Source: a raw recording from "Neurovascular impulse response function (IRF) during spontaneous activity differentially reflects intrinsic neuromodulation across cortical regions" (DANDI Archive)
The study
The authors use widefield imaging of dorsal cortex in awake, head-fixed mice to ask how spontaneous neuronal activity relates to haemodynamics, and whether neuromodulators matter. Pupil, whisking and body movement track arousal.

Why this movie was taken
It is one of many resting-state recordings, not chosen for its content, with no stimulus. The female Thy1-jRGECO1a mouse has windows over both hemispheres, anterior up (possibly rotated or mirrored). Three panels show the same field: left, neuronal calcium (jRGECO1a); middle, acetylcholine (GRAB-ACh); right, total haemoglobin (blood volume). Brighter means above each pixel's clip median; outside exposed cortex is black. Ranges, black to white: calcium -6.6 to +7.1% dF/F, GRAB -3.0 to +3.8% dF/F, haemoglobin -2.3 to +2.1 uM. The 54 s excerpt has 181 frames, 0.3 s apart; in the middle and right panels every other frame is interpolated. Fluorescence was corrected for haemoglobin absorption, but vessel artefacts can remain; images are smoothed, motion and bleaching were not corrected, and single cells are not resolved. Pupil was mostly 19-27% of eye diameter, 31% at 6-8 s; movement varied throughout. No spatial scale.

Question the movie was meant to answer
How do calcium, acetylcholine and blood volume vary over the cortex at rest, and are their changes related in space or time?

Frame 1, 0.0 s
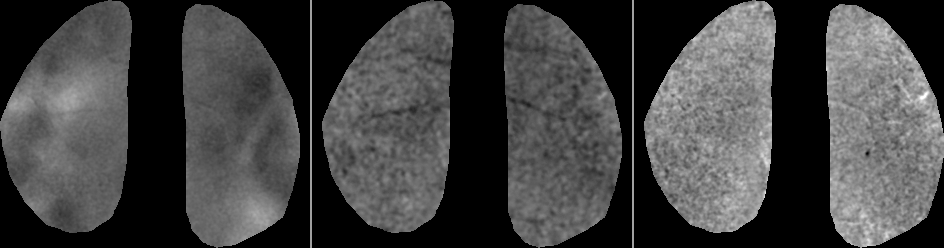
Pyramidal neurons of the dorsal cortex are being watched together with the cholinergic input that modulates them and the blood vessels that supply them. In Thy1-jRGECO1a mice the calcium signal comes mainly from excitatory cells, pooled over cell bodies and neuropil. GRAB-ACh reports extracellular acetylcholine, supplied largely by basal forebrain axons whose firing tends to rise with arousal. Total haemoglobin rises when arterioles dilate; in other work this typically follows local neuronal activity by about a second, though noradrenaline and acetylcholine can also change vessel tone. With no stimulus, the recording asks how far these three signals share maps and timing.

At this moment neuronal activity is local and differs between hemispheres. One has a raised patch in mid-cortex, probably sensorimotor, and another at its lateral edge, beside a less active lateral region; the other is low anterolaterally and raised at its posterolateral corner, perhaps visual cortex. Acetylcholine shows no matching patches and sits near or slightly below its median, its dark lines being probable vessel artefacts. Blood volume is modestly raised across both hemispheres, also without copying the calcium map, so it may reflect earlier activity or a brain-wide vascular state; one frame cannot separate these.

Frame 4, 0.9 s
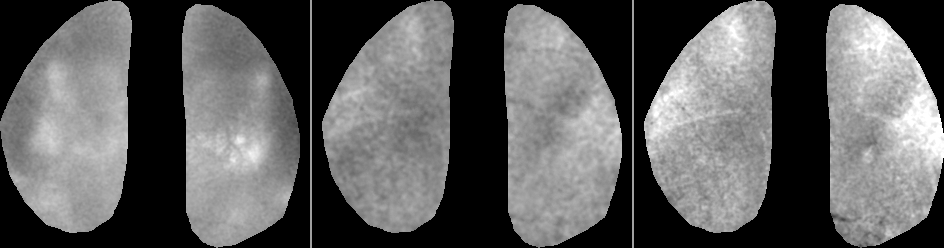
Pyramidal neurons in lateral cortex, probably somatosensory including whisker areas, fired a brief burst in both hemispheres at nearly the same time. Calcium there went off the top of the range at 0.3 s and was below its surroundings by 0.6 s. Activity then appeared in small anterolateral spots on both sides, and by 0.9 s was broader, strongest in a posterior-central patch of one hemisphere crossed by vessel shadows. Callosal links or shared thalamic drive could synchronise the two sides; at 0.3 s per frame, this may be a travelling sequence or separate events.

Blood volume now rises in lateral cortex on both sides, beginning as the burst ends, as local neurovascular coupling would predict. It also rises anteriorly, where calcium increased more weakly, so a shared vascular or arousal drive may contribute. Acetylcholine climbs broadly, without the sharp calcium burst. Its uneven pattern partly resembles blood volume, so residual haemoglobin absorption could contribute, and interpolation blurs its onset.

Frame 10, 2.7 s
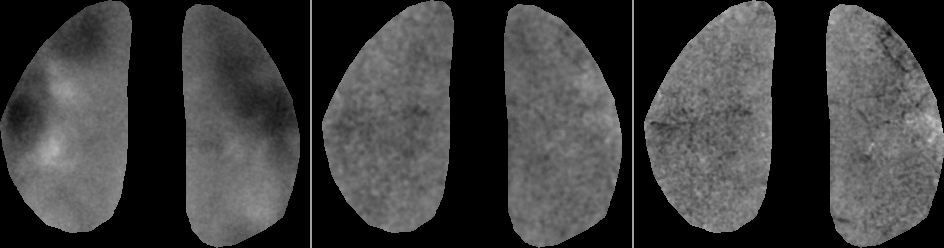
Blood volume completes a brief local rise and fall. It peaks at about 1.2 s in lateral cortex, roughly 0.9 s after the calcium burst there, and most strongly in one hemisphere. A vessel running from that patch toward the midline stands out at 1.5-1.8 s, just after the tissue peak; it could be a dilated pial artery feeding the patch or a vein draining it. Blood volume then drains, falling below its median almost everywhere by 2.4 s, with only a lateral remnant, and partly recovers by 2.7 s. The timing fits neurovascular coupling, while the wide fall suggests a shared vascular or arousal influence too.

Acetylcholine also peaks near 1.2 s, as a full cortex-wide pulse during a period of body movement, then returns to about median by 2.4 s. Its rise is strongest anteromedially in one hemisphere, where blood volume is less raised, supporting some real release, but the vessel-shaped lines point to residual haemoglobin artefact.

Pyramidal activity moves faster: it sinks by 1.8 s, flares anterolaterally and posteriorly on both sides at 2.4 s, then drops anterolaterally within 0.3 s. Blood volume shows no matching local rise yet.

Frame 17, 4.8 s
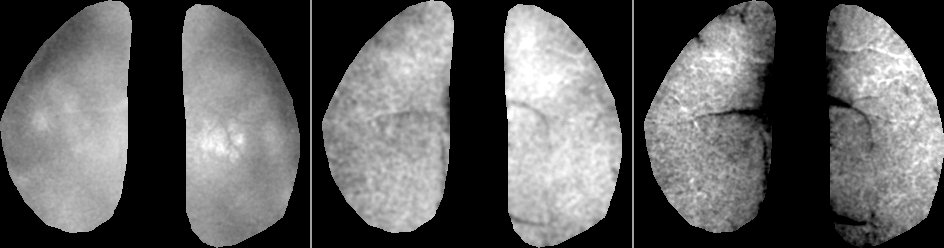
A cortex-wide switch in state probably begins here. Until 4.2 s acetylcholine is low, with only a faint anterolateral rise; by 4.8 s it is high across both hemispheres, strongest anteromedially in one. The basal forebrain is probably driving this, with arousal: body movement is high at 4-6 s, and cholinergic axons are known to track whisker and body movements (PMC10238096). Acetylcholine also climbs posteriorly, where blood volume stays near or below its median, so haemoglobin residue alone explains it poorly.

Pyramidal activity first keeps flickering in bilateral lateral patches, strongly at 3.9 and 4.5 s. By 4.8 s these fade and activity is more even and medial, with one posterior-central focus, as expected for desynchronised cortex.

Blood volume builds anterolaterally from 3.6 s, following repeated local firing, but falls sharply along the midline and in large vessels joining it. These are probably veins toward the sagittal sinus, emptied during movement, as draining veins do at the onset of locomotion in other mice (PMC11931294); the vessel that filled at 1.5 s may be one of them. The midline-directed vessel shows a single trough without a bright flank, which favours emptying over sideways brain motion.

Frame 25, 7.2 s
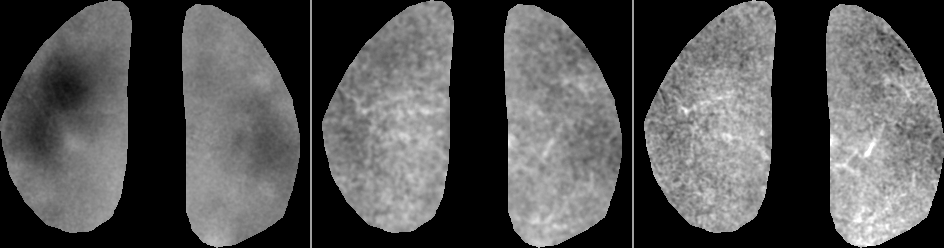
Pyramidal neurons across medial and posterior cortex join a strong activation, followed by a slump. The posterior-central focus in one hemisphere persists from 4.8 s, then expands and saturates at 6.0 s while the opposite hemisphere brightens somewhat less. Movement-related hindlimb or trunk input is a possible driver. By 6.9 s activity has collapsed, and by 7.2 s one anterolateral-to-lateral region is deeply low, with a milder lateral dip opposite, perhaps a synchronous pause in firing.

Acetylcholine stays on a plateau for about two seconds, highest at 6.0 s and strongest anteromedially in the hemisphere with the stronger focus. It is sustained release rather than a brief pulse. It has fallen by about half at 7.2 s but is still above median, so the calcium slump begins before cholinergic tone has gone. Midline blood volume dips again at 6.0 s with the strongest posterior-central firing, so movement may contribute to both.

A vessel inside the posterior-central focus goes from below its surroundings at 5.4 s to well above them at 6.6-7.2 s, after the calcium peak. It may be a dilating arteriole responding to local firing, but one swing cannot separate this from a vein filling as the midline dip recovers.

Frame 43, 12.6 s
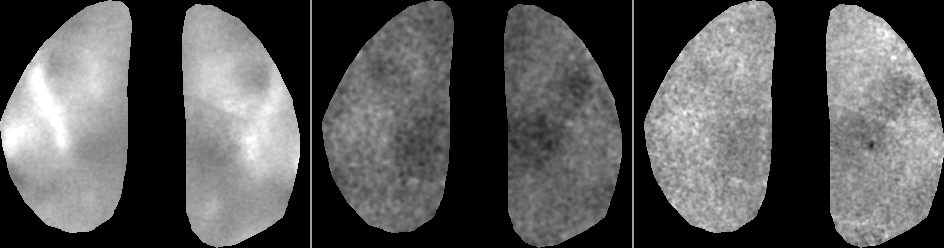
Pyramidal neurons in lateral and anterolateral cortex swing between strong activity and near-silence, with one strong cholinergic pulse between two troughs. Acetylcholine is lowest near 8.4 s, when anterolateral areas burst on both sides. Calcium then rises broadly at 9.3 s, with the posterior-central focus active, and acetylcholine surges by 9.6 s, again highest anteromedially in one hemisphere. Body movement is raised in this period, so brief arousal probably drives both. Acetylcholine is back near median by 10.8 s and then sinks, lowest in mid-medial cortex.

Anterolateral firing drops deeply in one hemisphere at 10.8 s, more mildly opposite, then is high on both sides by 11.7 s. By 12.6 s a narrow, saturated lateral band has formed, with a weaker mirror partner. This suggests callosal or shared thalamic drive to matching areas, probably somatosensory; a wavefront is possible.

Midline-directed vessels darken together in acetylcholine and blood volume at 8.1 s, suggesting overcorrection or motion. The posterior-central vessel goes from full to below its surroundings by 9.6 s and emptiest at 10.8 s, although calcium rises around it at 9.3 s. An arteriolar undershoot is possible, but local firing does not reliably predict filling.

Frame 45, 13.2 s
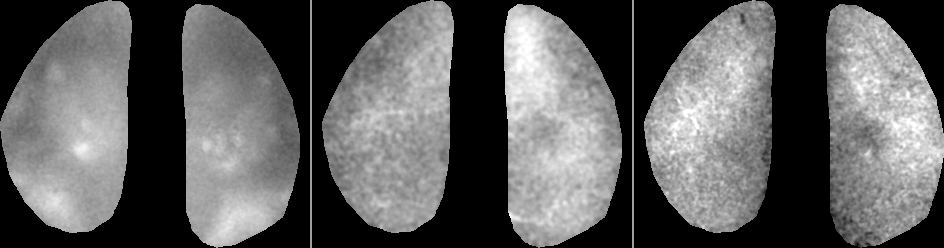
Pyramidal activity moves from lateral to medial cortex as a new cholinergic pulse arrives. The lateral bands are gone by 12.9 s, leaving lateral cortex below median on both sides, while the posterior-central focus saturates in one hemisphere and its partner rises more weakly. By 13.2 s the first focus has shrunk to small spots while the opposite focus reaches its own peak, about 0.3 s later, and both posterolateral corners, perhaps visual cortex, become active. This rapid relay could be a travelling sequence or successive inputs, for example movement-related.

Acetylcholine climbs from low to high in 0.6 s, strongest anteromedially in the hemisphere whose focus fired first, as at 6.0 and 9.6 s. Probably basal forebrain activity and movement rise together. Interpolation prevents deciding whether acetylcholine or calcium leads. The pupil does not repeat its 6–8 s widening, so such pulses need not require a large dilation.

Blood volume rises laterally on both sides, fitting a delayed response to the bands, but dips at the midline and posterior edge. Posterior-central cortex stays relatively low, too soon for a full response there.

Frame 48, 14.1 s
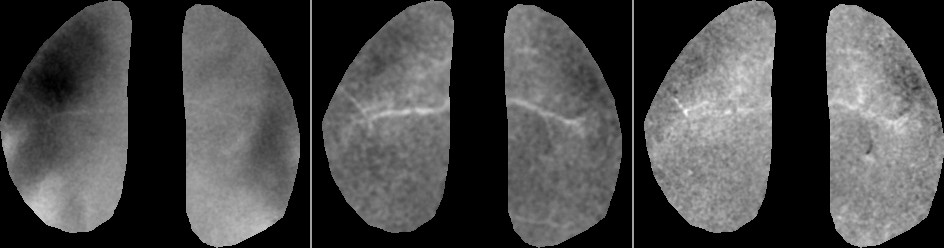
Pyramidal neurons in anterolateral cortex fall into a deep, probably synchronous pause as the cholinergic pulse ends. One hemisphere still has weak mid-cortical activity at 13.5 s; by 13.8 s calcium is low there, and by 14.1 s the low has deepened and spread anteriorly and laterally, while a lateral-edge patch and the posterolateral corner stay active. The opposite side dips mainly laterally. This resembles the burst and slump of 6.0–7.2 s. In both, the slump begins while acetylcholine is falling but still above median, so withdrawal of cholinergic tone may favour local down states, though post-burst inhibition could also silence these cells.

Acetylcholine halves by 13.8 s and is near median by 14.1 s. The bright lines crossing both hemispheres in that channel lie on filling vessels, but they are far stronger there than in blood volume, so overcorrection may not be their only source.

Blood volume peaks across most of cortex at 13.8 s, about 1.2 s after the broad calcium peak at 12.6 s, and the midline refills with it. Around the posterior-central burst it rises less than elsewhere, and the vessel there falls below its surroundings, so local firing explains little of the pattern.

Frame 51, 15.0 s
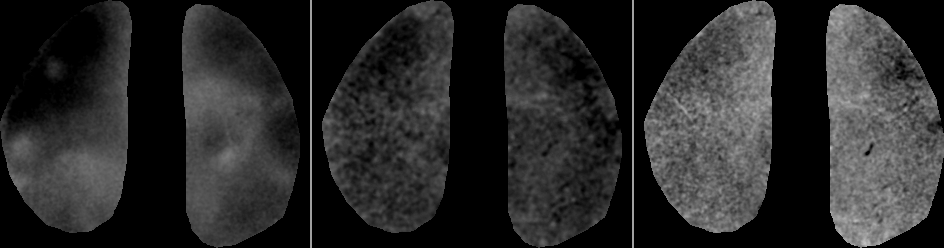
Pyramidal neurons alternate between silence and brief firing while acetylcholine keeps falling, a pattern resembling the slow up-and-down fluctuations of quieter cortex. The anterolateral low reaches both hemispheres by 14.4 s, then lateral patches fire together on both sides at 14.7 s, again suggesting callosal or shared thalamic drive. By 15.0 s nearly the whole dorsal cortex is silent: well over half of each hemisphere is more than 3% below median, deepest anterolaterally in one, where a small active island survives. The pause is therefore broken by one burst and then becomes cortex-wide, lasting about one frame at this depth.

Acetylcholine reaches its lowest so far, on both sides, while blood volume stays near median over much of cortex, so a real cholinergic decline is likely. Its lines fade as the vessels do.

Blood volume falls anterolaterally on both sides by 14.4 s and stays low to 15.0 s. This could follow the calcium lows from 13.8 s by a fraction of a second, but the 14.7 s burst produces no clear rise yet. The posterior-central vessel stays empty beside weak local firing.

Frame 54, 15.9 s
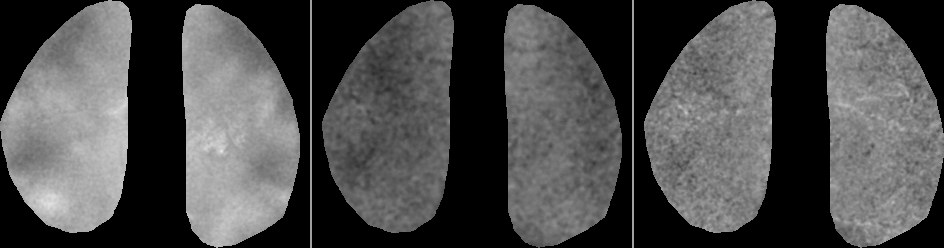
Pyramidal neurons leave the deep pause through a rapid rebound, and cortex then shifts toward broad activity. By 15.3 s the previously silent anterolateral edge fires, with a matching patch opposite. By 15.6 s the strongest activity lies farther back at the lateral edge, saturated in one hemisphere and weaker in its partner. By 15.9 s this has gone, and calcium is raised widely, including medially and at a posterolateral corner. A wave along the edge is possible, as are successive inputs to linked somatosensory areas.

Acetylcholine stays low during the lateral burst and begins a diffuse partial recovery only by 15.9 s, so such bursts need no cholinergic pulse. The broad activation and recovery could share a mild arousal change.

Blood volume's anterolateral dip eases, most clearly in the hemisphere opposite the strongest burst. This fits a delayed response to 14.7 s firing; 15.6 s is too recent. The dark posterior-central vessel fades, but vessel-like texture in the calcium focus there suggests possible motion.

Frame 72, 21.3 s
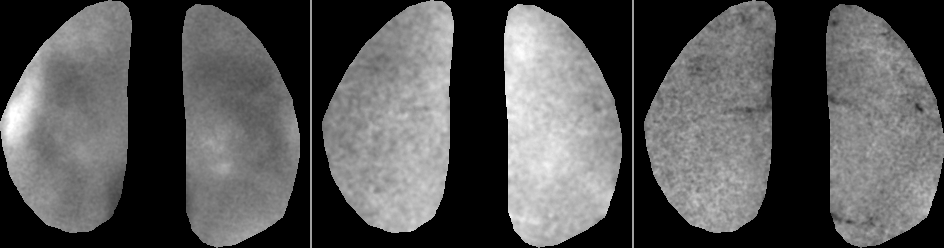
Cholinergic tone surges strongly again by 21.0 s, after a restless interval. A weaker pulse at 16.2 s is largely confined to one hemisphere, highest anteromedially; acetylcholine then falls to 17.4 s, hovers near median at 18.0-18.6 s, rises slightly at 19.2 s and is low again at 20.4 s. The 21.0 s surge is highest in the hemisphere with the stronger posterior-central focus, which fires strongly at its start and has weakened by 21.3 s. That focus also fires strongly at 18.0 s with acetylcholine only near median, so it does not need a cholinergic pulse.

Pyramidal neurons at both posterolateral corners, perhaps visual cortex, fall silent together at 16.5-16.8 s and fire together at 19.8 and 20.7 s, suggesting shared drive. Lateral firing is less symmetrical: one hemisphere has a burst at 20.4 s, fades, then a saturated anterior-posterior band at 21.3 s, neither with a strong partner, so callosal or thalamic coupling does not always recruit both sides.

Midline vessels darken profoundly at 18.0-18.6 s, together with the posterior-central firing, and recover by 19.2 s, probably through movement-related venous emptying. Acetylcholine shows the same shape but calcium does not, pointing to overcorrection there. Anterolateral blood volume is lowest at 19.8 s on both sides, only 0.3 s after one side's deep calcium low and without an equal low opposite, so local coupling explains it poorly.

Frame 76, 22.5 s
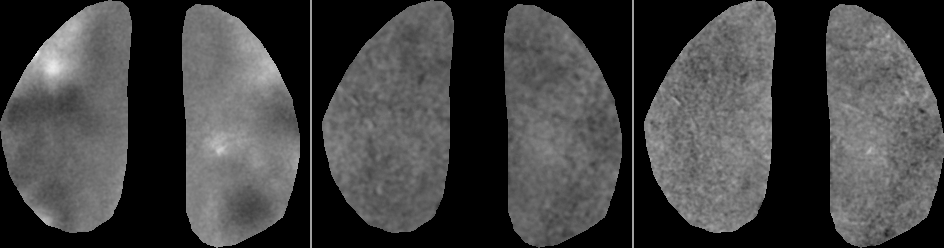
Acetylcholine's surge ends abruptly, and pyramidal neurons go from scattered firing to sharply divided activity and silence. Acetylcholine is still high at 21.6 s, most of all anteromedially in one hemisphere, but is back to about median on both sides by 22.2 s. Release probably stopped while acetylcholinesterase cleared the transmitter, though a fall this fast could include motion or haemoglobin residue, especially laterally where blood volume dips too.

The one-sided lateral band vanishes by 21.6 s, then lateral patches fire together in both hemispheres at 21.9 s, so recruitment of the opposite side varies from burst to burst. By 22.5 s anterolateral cortex fires, strongly on one side, while cortex just behind it is deeply low. This again puts local pauses after a cholinergic pulse, although post-burst inhibition remains possible.

Blood volume in the stronger posterior-central focus is only slightly raised at 21.6 s, about 0.6 s after its strongest firing, and returns to median by 22.2 s while lateral cortex drops lower. This is at most a weak local response. The saturated lateral band leaves no clear rise either.

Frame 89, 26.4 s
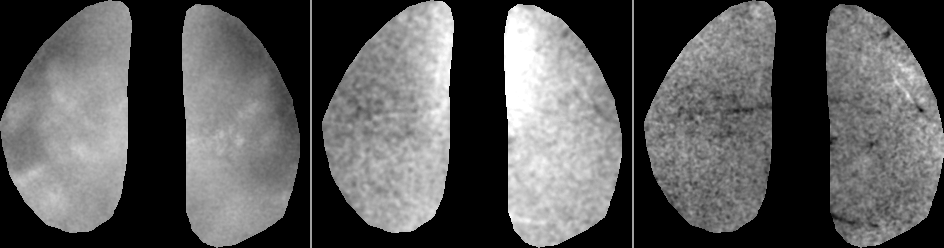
Acetylcholine pulses twice in this interval, each time as pyramidal activity changes from bilateral local bursts to a more even, medial pattern. Anterolateral cortex fires in both hemispheres at 23.1 s with a deep low just behind. By 24.0 s acetylcholine is raised, clearly so anteromedially in one hemisphere, the posterior-central foci are active and midline vessels empty sharply, together suggesting a movement. Lateral edges then fire together at 24.6 s, and the anterolateral pattern returns by 25.8 s with acetylcholine slightly low. Shared thalamic or callosal drive to matching areas is probable.

By 26.4 s acetylcholine saturates anteromedially in one hemisphere and rises along the facing midline, while anterolateral firing collapses. Basal forebrain activation and desynchronisation probably explain this, as at 4.8 s. Blood volume is mostly low without the same medial gradient, so haemoglobin residue is an unlikely sole cause.

Blood volume rises slightly anterolaterally at 23.4–23.7 s, fitting a delayed response to the first burst. At 26.4 s, about 0.6 s after the second burst, one anterolateral vessel fills along most of its length while its lateral end is still empty. This looks more like a dilating arteriole than brain motion, which should shift bright and dark edges side by side.

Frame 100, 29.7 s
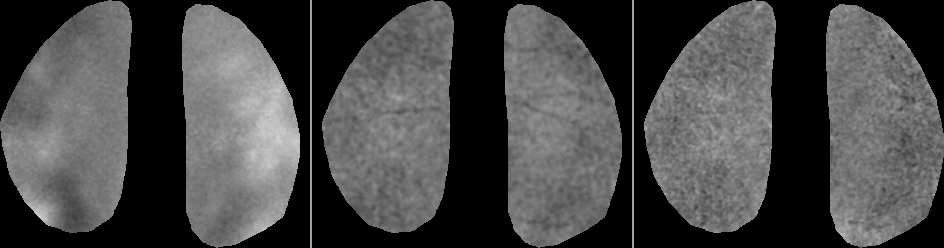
Pyramidal neurons alternate between lateral bursts and a posterior-central and medial pattern, while acetylcholine stays mostly raised through two further pulses. One lateral region fires strongly at 27.0 s, as acetylcholine dips to about half, while posterior cortex goes low. Acetylcholine then returns to its 26.4 s level at 27.6 s and goes higher still at 28.8 s, saturating anteromedially in one hemisphere. The posterior-central focus fires with each peak, at 27.3–27.6 and 28.8–29.1 s, and midline vessels empty at 28.8 s. Body and whisker movement are high, so repeated arousal probably shapes this alternation. Yet a lateral burst at 28.2 s and a broad calcium low at 28.5 s both occur with acetylcholine raised, so high tone does not exclude either. By 29.7 s acetylcholine is near median, and lateral firing is strong on one side while both posterolateral corners are active.

The anterolateral vessel that began filling at 26.4 s is full along its length at 27.0 s, about 1.2 s after the 25.8 s burst, and drains by 27.6–28.2 s: good evidence for a local response. Blood volume also rises across the hemisphere that fired at 27.0 s, wider than the burst. Opposite lateral cortex shows no rise by 29.4 s after its 28.2 s firing, so local coupling is inconsistent. The dark lines in acetylcholine at 29.7 s lack equally clear blood-volume counterparts, favouring motion over overcorrection alone.

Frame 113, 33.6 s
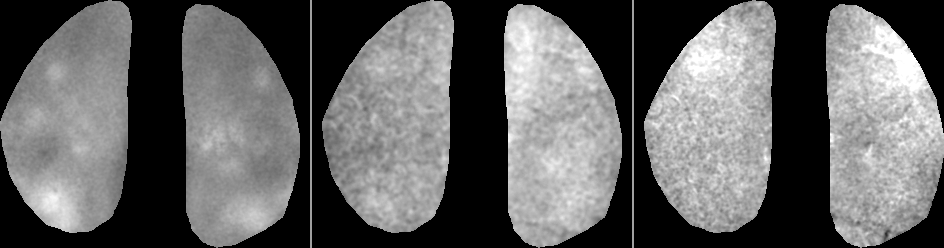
Pyramidal neurons pass through a long cortex-wide silence, then rebound in alternating bursts on both sides. Calcium collapses anteriorly and laterally at 30.0–30.3 s, sparing posterior cortex in one hemisphere. By 30.6 s posterior cortex is off the bottom of the range on both sides, where much of it stays until 31.5 s. It is about as deep as the 15.0 s silence but lasts about a second rather than one frame. Recovery is not one sweep: lateral areas fire at 31.2 s, anterolateral areas at 31.8 s, one lateral edge saturates at 32.1 s, anterolateral areas fire strongly on both sides at 32.4–32.7 s, and both lateral edges saturate at 33.0 s. Alternating recruitment of neighbouring areas by shared inputs fits better than a single backward wave; sampling at 0.3 s leaves the path between them unknown.

Acetylcholine is low in the silence and near median during the strongest bursts, so synchronous bursts again need no cholinergic pulse. It surges only by 33.6 s, as activity becomes milder, posterior-central and posterolateral, probably with rising arousal.

Blood volume climbs from about 32 s and peaks anterolaterally on both sides at 33.6 s, 0.9–1.2 s after the burst there: good evidence for neurovascular coupling. The posterior silence leaves no fall, however, and the rise spreads widely. Acetylcholine is strongest anteromedially in one hemisphere instead, so haemoglobin residue explains its surge poorly.

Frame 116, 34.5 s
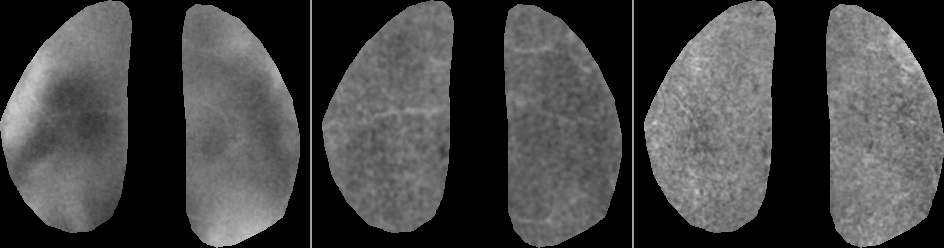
Pyramidal activity breaks into neighbouring zones of firing and silence as a short cholinergic pulse ends. Lateral edges fire on both sides at 33.9 s, more strongly in one hemisphere, whose posterolateral corner falls silent while the opposite corner stays active. Both anterolateral regions are low by 34.2 s. By 34.5 s the deepest low lies in mid-cortex beside an extended lateral band. A moving down state could explain this, as could local inhibition around successive bursts.

Acetylcholine declines steadily, from strongly raised at 33.6 s to slightly below median by about 34.5 s. The corner's silence begins while acetylcholine is still raised, so low cholinergic tone is not required. The bright vessel lines match blood volume at 34.2 s but outlast it at 34.5 s, so overcorrection alone may not explain them.

Blood volume's anterolateral rise mostly drains within 0.9 s. Lateral cortex was also raised at 33.6 s, 0.6 s after the saturated 33.0 s bursts, but hardly more than cortex as a whole, and it drains too. A lateral response may therefore be hidden in the shared rise, so coupling here is less spatially specific than the anterolateral response suggested.

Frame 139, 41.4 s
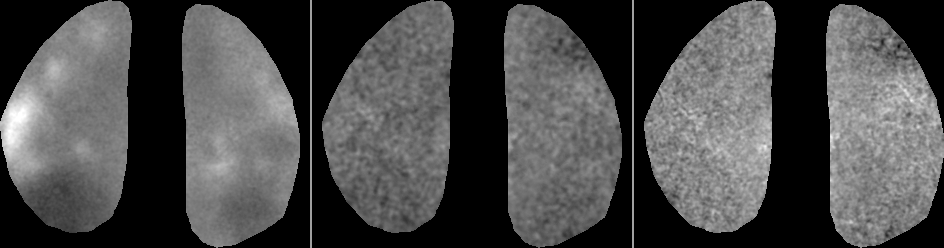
Pyramidal neurons pass through repeated movement-like activations of posterior-central cortex and one abrupt silence. At 35.1–35.4 s the posterior-central focus in one hemisphere fires strongly while anterolateral cortex is low, and midline vessels empty more deeply than at any earlier time. Acetylcholine stays below median then and only near median at 36.0 s, so neither event requires a cholinergic pulse. It is very low at 37.2 s, just before both lateral edges saturate at 37.5 s, then rises briefly at 37.8 s, mainly anteromedially in one hemisphere, and more broadly at 39.0 s. The midline empties and the posterior-central focus fires with both, which supports a shared movement or arousal source.

At 40.2 s, with acetylcholine low, posteromedial cortex on both sides drops off the bottom of the calcium range, perhaps retrosplenial and medial visual areas. Most of one hemisphere is low, but a posterolateral patch opposite keeps firing. The silence is about as deep as at 30.6 s but shorter: calcium has rebounded by 40.5 s. A synchronous down state is likely, though acetylcholine is also lowest posteriorly, so a shared optical artefact is possible. By 40.8 s acetylcholine is raised anteromedially in one hemisphere, posterior-central cortex fires and the midline empties again. At 41.4 s one lateral edge saturates with only a weak partner.

Blood volume falls posteromedially at 40.8 s, 0.6 s after the silence, but it falls across cortex with the midline emptying and recovers by 41.4 s, so a local response cannot be isolated.

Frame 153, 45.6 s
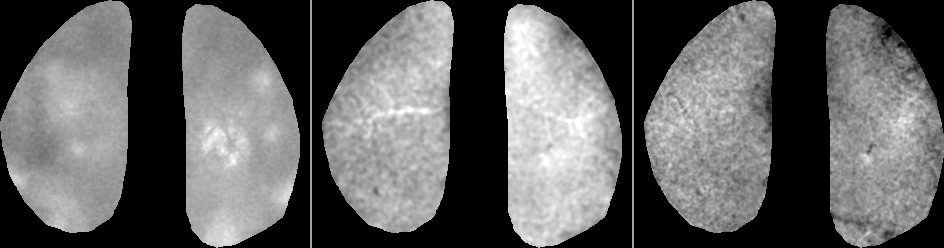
Acetylcholine climbs out of a deep trough into two closely spaced pulses, and pyramidal activity changes from paired lateral bursts and pauses to an even, posterior-central pattern. With acetylcholine low, anterolateral cortex falls silent on both sides by 42.3 s, then lateral and posterolateral areas fire together at 42.9 s. By 44.1 s oblique bands of activity lie behind matching anterior silences, suggesting shared thalamic or callosal drive. Acetylcholine is still slightly low at 43.8 s and high by 44.4 s, so interpolation leaves its level during the bands unknown. It sags to about half at 45.0 s and peaks again at 45.6 s, both times highest anteromedially in one hemisphere, the second beside the active focus. Body movement in these two seconds is the strongest of the clip so far, so arousal or movement probably drives both pulses.

Lateral blood volume peaks on one side at 43.8 s, 0.9 s after the 42.9 s firing, and on the other at 45.0 s, 0.9 s after the bands, while one anterolateral region falls after its silence. These fit neurovascular coupling, but the other anterior silence leaves no comparable fall. Vessel lines in acetylcholine match filling vessels at 45.0 s but persist at 45.6 s after these fade, so overcorrection alone cannot explain them; the broad anteromedial surge has no blood-volume counterpart.

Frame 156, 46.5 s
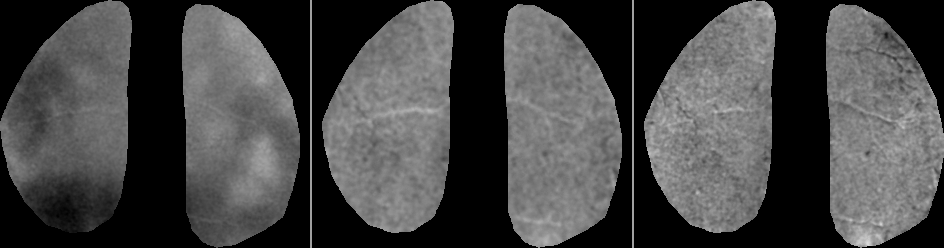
Pyramidal neurons at the back of the cortex go from firing to silence within about 0.6 s as the cholinergic surge ends. At 45.9 s the posterior-central focus has faded, the lateral edges fire, far more strongly in one hemisphere, and both posterior poles, perhaps visual cortex, are active. By 46.2 s lateral cortex is low on both sides. By 46.5 s one posterior pole is deeply silent; its partner dips less, beside a newly active posterolateral patch. This could be a local down state or post-burst inhibition, with shared drive too weak to match the two sides.

Acetylcholine falls steadily but is still slightly above median at 46.5 s, and it has no sharp posterior edge like the calcium low. Low cholinergic tone is therefore not needed for this silence, and a shared optical artefact is less likely here than at 40.2 s.

Blood volume evens out as the midline darkening clears and the lateral rise drains. No broad posterior-central rise follows the 45.6 s focus, again limiting local coupling. Vessel lines now appear in all three signals, so motion or residual haemoglobin contributes.

